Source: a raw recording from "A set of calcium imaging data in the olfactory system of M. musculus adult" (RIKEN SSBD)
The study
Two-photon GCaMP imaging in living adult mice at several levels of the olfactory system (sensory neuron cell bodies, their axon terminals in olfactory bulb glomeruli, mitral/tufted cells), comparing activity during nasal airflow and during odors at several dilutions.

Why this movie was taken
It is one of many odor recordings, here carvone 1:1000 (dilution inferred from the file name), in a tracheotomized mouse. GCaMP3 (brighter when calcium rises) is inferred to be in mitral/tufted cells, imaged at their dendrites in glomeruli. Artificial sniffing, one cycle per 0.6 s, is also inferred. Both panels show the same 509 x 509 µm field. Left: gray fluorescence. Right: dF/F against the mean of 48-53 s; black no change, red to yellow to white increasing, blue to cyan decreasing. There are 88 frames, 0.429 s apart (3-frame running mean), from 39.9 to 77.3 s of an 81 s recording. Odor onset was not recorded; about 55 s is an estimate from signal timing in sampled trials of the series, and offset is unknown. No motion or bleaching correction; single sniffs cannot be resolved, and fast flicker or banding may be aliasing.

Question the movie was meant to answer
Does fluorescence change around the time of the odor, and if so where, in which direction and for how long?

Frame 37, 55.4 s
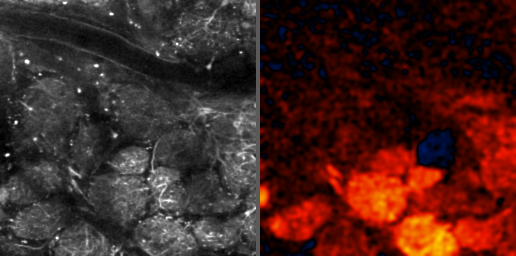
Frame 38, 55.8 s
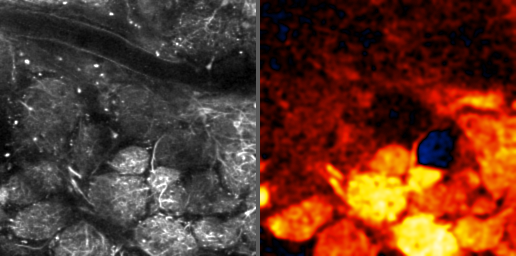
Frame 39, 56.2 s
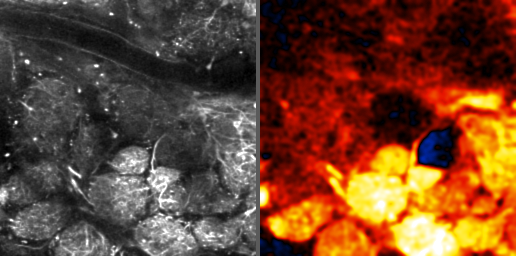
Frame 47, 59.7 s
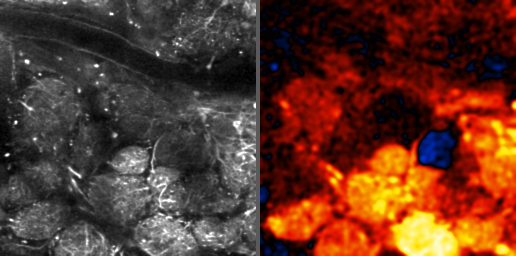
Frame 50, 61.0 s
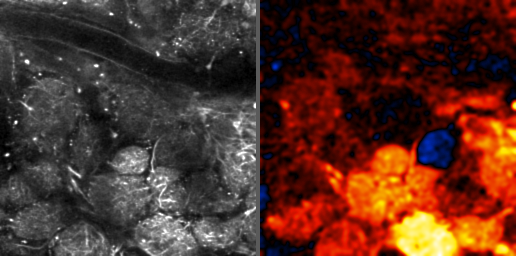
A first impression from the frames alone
One glomerulus is suppressed for the whole response, then shows growing sniff-like swings above rest. Seen: mitral/tufted tufts drop to about -4% within one displayed frame of the neighbours' excitation (55.4 s). They reach about -10% and hold while neighbouring excitation decays. They return to near baseline in the frame of the collapse (67.8 s), then pulse above rest at about 69.6, 71.3, 72.6-73.0, 74.3, 75.6 and 77.3 s, with the glomerular outline. The dimming does not track the decay of neighbouring excitation, so inhibition simply proportional to local activity fits poorly. Known: calcium suppression in these cells can accompany reduced glutamate input (PMC8059884). Inference: carvone removes airflow-driven sensory input, which returns to rested axons or to tufts released from inhibition.

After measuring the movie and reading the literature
Odor dims one airflow-driven glomerulus, which then rebounds
In one imaged field of a mouse smell centre, one cluster of nerve-cell branches that pulsed with each artificial sniff of air dimmed and lost about half of its pulsing while carvone excited its neighbours, then became brighter than before and pulsed more strongly, in three of three trials.

A glomerulus gathers the axons of one receptor type onto the dendrites of its own mitral and tufted cells. In this field most glomeruli brighten strongly to carvone. One dims, in three of three trials. That is one glomerulus in one field, probably one animal. What causes it was not testable: sensory axons were not imaged, inhibition was not blocked, and there is no airflow-stop movie.

The dimming is seen, not processed into being. With masks drawn only on the other two trials, fluorescence falls by 13-18% and later rises 12-15% above rest. The first reader's -10% was too small. Drift is at most 0.1 pixel, and light from bright neighbours would brighten this area. Of 841 grid discs, the eight that fall below -8% in all three trials lie here. The extent is less certain. The whole outline that pulses before odor is near zero on average: its centre dims by 11-15%, its rim brightens, perhaps with neighbour light.

The swings are sniffs, but not new after odor. A 0.6 s sniff sampled every 0.43 s must appear as 0.66 Hz; the peak is there in nine of nine trial-epochs, and scan-line phase agrees in nine of nine for this glomerulus (47 of 54 across six regions; seven disagree). Ripple is about 15% of rest before odor, 7-8% during and 19-21% after. Scaled to current brightness, both changes are smaller but keep their direction in all three trials. Of seven regions compared, only this one pulses more after odor in every trial; the other six end at or below their baseline brightness. Within the post-odor period the ripple hardly grows.

The simplest reading, inferred, is that sniff-driven excitation of these dendrites is reduced at some level (about 80%). Residual ripple is no larger than the field median, so some may be stray light; its phase does not settle this. Carvone may act on the sensory neurons, or excited neighbours may inhibit axons or dendrites. The dip barely follows the neighbours' decay, but scatter or saturation could explain that, so the first reader's case against inhibition is weak.

Much is known. The nearest paper opened, PMC3578271, shows odor-inhibited juxtaglomerular neurons rebounding in 4 of 7. PMC8059884 ties suppression to less glutamate, and PMC11908152 to surrounding excitation. What is left is a single case followed through its airflow ripple before, during and after suppression, ending higher than it began. The likely source paper could not be opened and may show this glomerulus in Figure S4. Imaging its sensory axons, and stopping airflow without odor, would decide.

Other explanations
1. Lateral or feedforward inhibition from excited neighbours, with post-inhibitory rebound; about 0.45 (overlaps with the main reading, since presynaptic inhibition also lowers input). For: same onset; surrounded by excited glomeruli; suppression correlates with excitation across glomeruli (PMC11908152); odor-inhibited juxtaglomerular neurons rebound in 4/7 (PMC3578271). Against, weakly: neighbour excitation falls 67 to 29, 69 to 31 and 78 to 38% while the dip changes only -19.0 to -15.7, -21.7 to -18.6 and -15.3 to -13.3%. Scatter, saturation or inhibition from outside the field can explain that, so the reader's argument is not decisive. Other rippling glomeruli are excited and the unresponsive one above shows no dip, which fits either selective inhibition or receptor specificity.
2. Scattered light or display artefact; below 0.03 for the central dip. Scatter would brighten it; gray and color panels agree; drift at most 0.1 px. Scatter probably does mask the rim and adds to residual ripple.
3. Ripple from motion, pulsation or scanner; below 0.05. It fills glomerular outlines and its phase at recording start differs between trials (46, 95, 341 degrees before odor). Against this dismissal: the large-vessel edge also shows structure in the ripple map.
4. True slow 0.66 Hz rhythm; below 0.05. 47 of 54 row slopes favour the sniff alias, 7 do not; this glomerulus 9 of 9.
5. Field-wide baseline shift after odor; below 0.05. The other 6 compared regions end below baseline, this one above.

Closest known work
NEAREST: PMC3578271 (Homma 2013, opened, passages read): odor-INHIBITED juxtaglomerular neurons lose calcium and spikes, resume rapidly after odor, and 4/7 rebound above the earlier rate. Same: inhibition then overshoot. Differs: single juxtaglomerular cells, not mitral/tufted dendrites of a glomerulus; no airflow ripple. 
PMC8059884 (opened, passages): suppressed mitral/tufted calcium is nearly always accompanied by lowered glutamate; suppressive calcium responses in 1.8% of pairs anesthetized, 21% awake; receptor inhibition, adaptation or external-tufted inhibition proposed. Same: glomerular suppression. Differs: no before/during/after ripple of a suppressed glomerulus in the passages read. 
PMC11908152 (opened, passages): odor-suppressed mitral/tufted glomeruli, suppression correlated with excitation. 
PMC6597857 (opened, passages): inhalation-linked suppression; clean-air responses in 9.5% of superficial tufted cells; small transients after odor blamed on leftover odor. 
PMC7378796 (opened, passages): sniff-locking without odor in sensory neurons and bulb output. 
PMC13116878 (opened, passages): airflow-dependent basal activity permitting graded decreases. 
PMC7335155 (opened, passages): receptor antagonism in mixtures, not of airflow drive in the passages read. 
Inagaki 2020 and Iwata 2017: seen only as citations, not opened. 
LEFT AS NEW: one glomerulus whose sniff ripple is followed before, during and after odor suppression, with a stronger ripple afterwards.

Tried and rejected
- First ROI was wrong: the label fell on background, so trace 'G' there is not the glomerulus; replaced in a check.
- The first submitted text claimed that all discs below -8% lay in this glomerulus from a list of only eight; the full grid was then printed and the claim held (8 of 8), but at -5% one vessel disc also appears.
- Mask selection: mask drawn on C5 odor frames favoured the dip; masks from the other two trials retain it, and the outline from pre-odor ripple dilutes it to about zero because its rim brightens. This counts against a claim about the entire glomerulus.
- Normalising ripple to current F: halving weakens (ratio 0.53/0.66/0.60), overshoot weakens (1.18/1.30/1.21), same direction in 3 of 3 (computed).
- Off-frequency control: raw amplitude at 0.662 Hz 1.37-4.1 against 0.01-1.53 at four other frequencies.
- Swings arising only after odor: rejected.
- Phase of the residual ripple as a contamination test: inconclusive; within about 22 degrees of neighbours but also within 12 degrees of its own earlier phase.
- Lateral inhibition excluded by neighbour decay: not decisive.
- PROCESSING: the 3-frame mean blurs onsets by about a frame and cuts the ripple to 0.19, so corrected absolute amplitudes are uncertain, but it cannot create a sniff peak absent from the raw data or reverse epoch ratios. Aliasing makes the visible 1.5 s pulses. Blur and single-plane imaging mix rim and neighbour light. The excerpt ends at 77.3 s, so the duration of the overshoot is unknown.

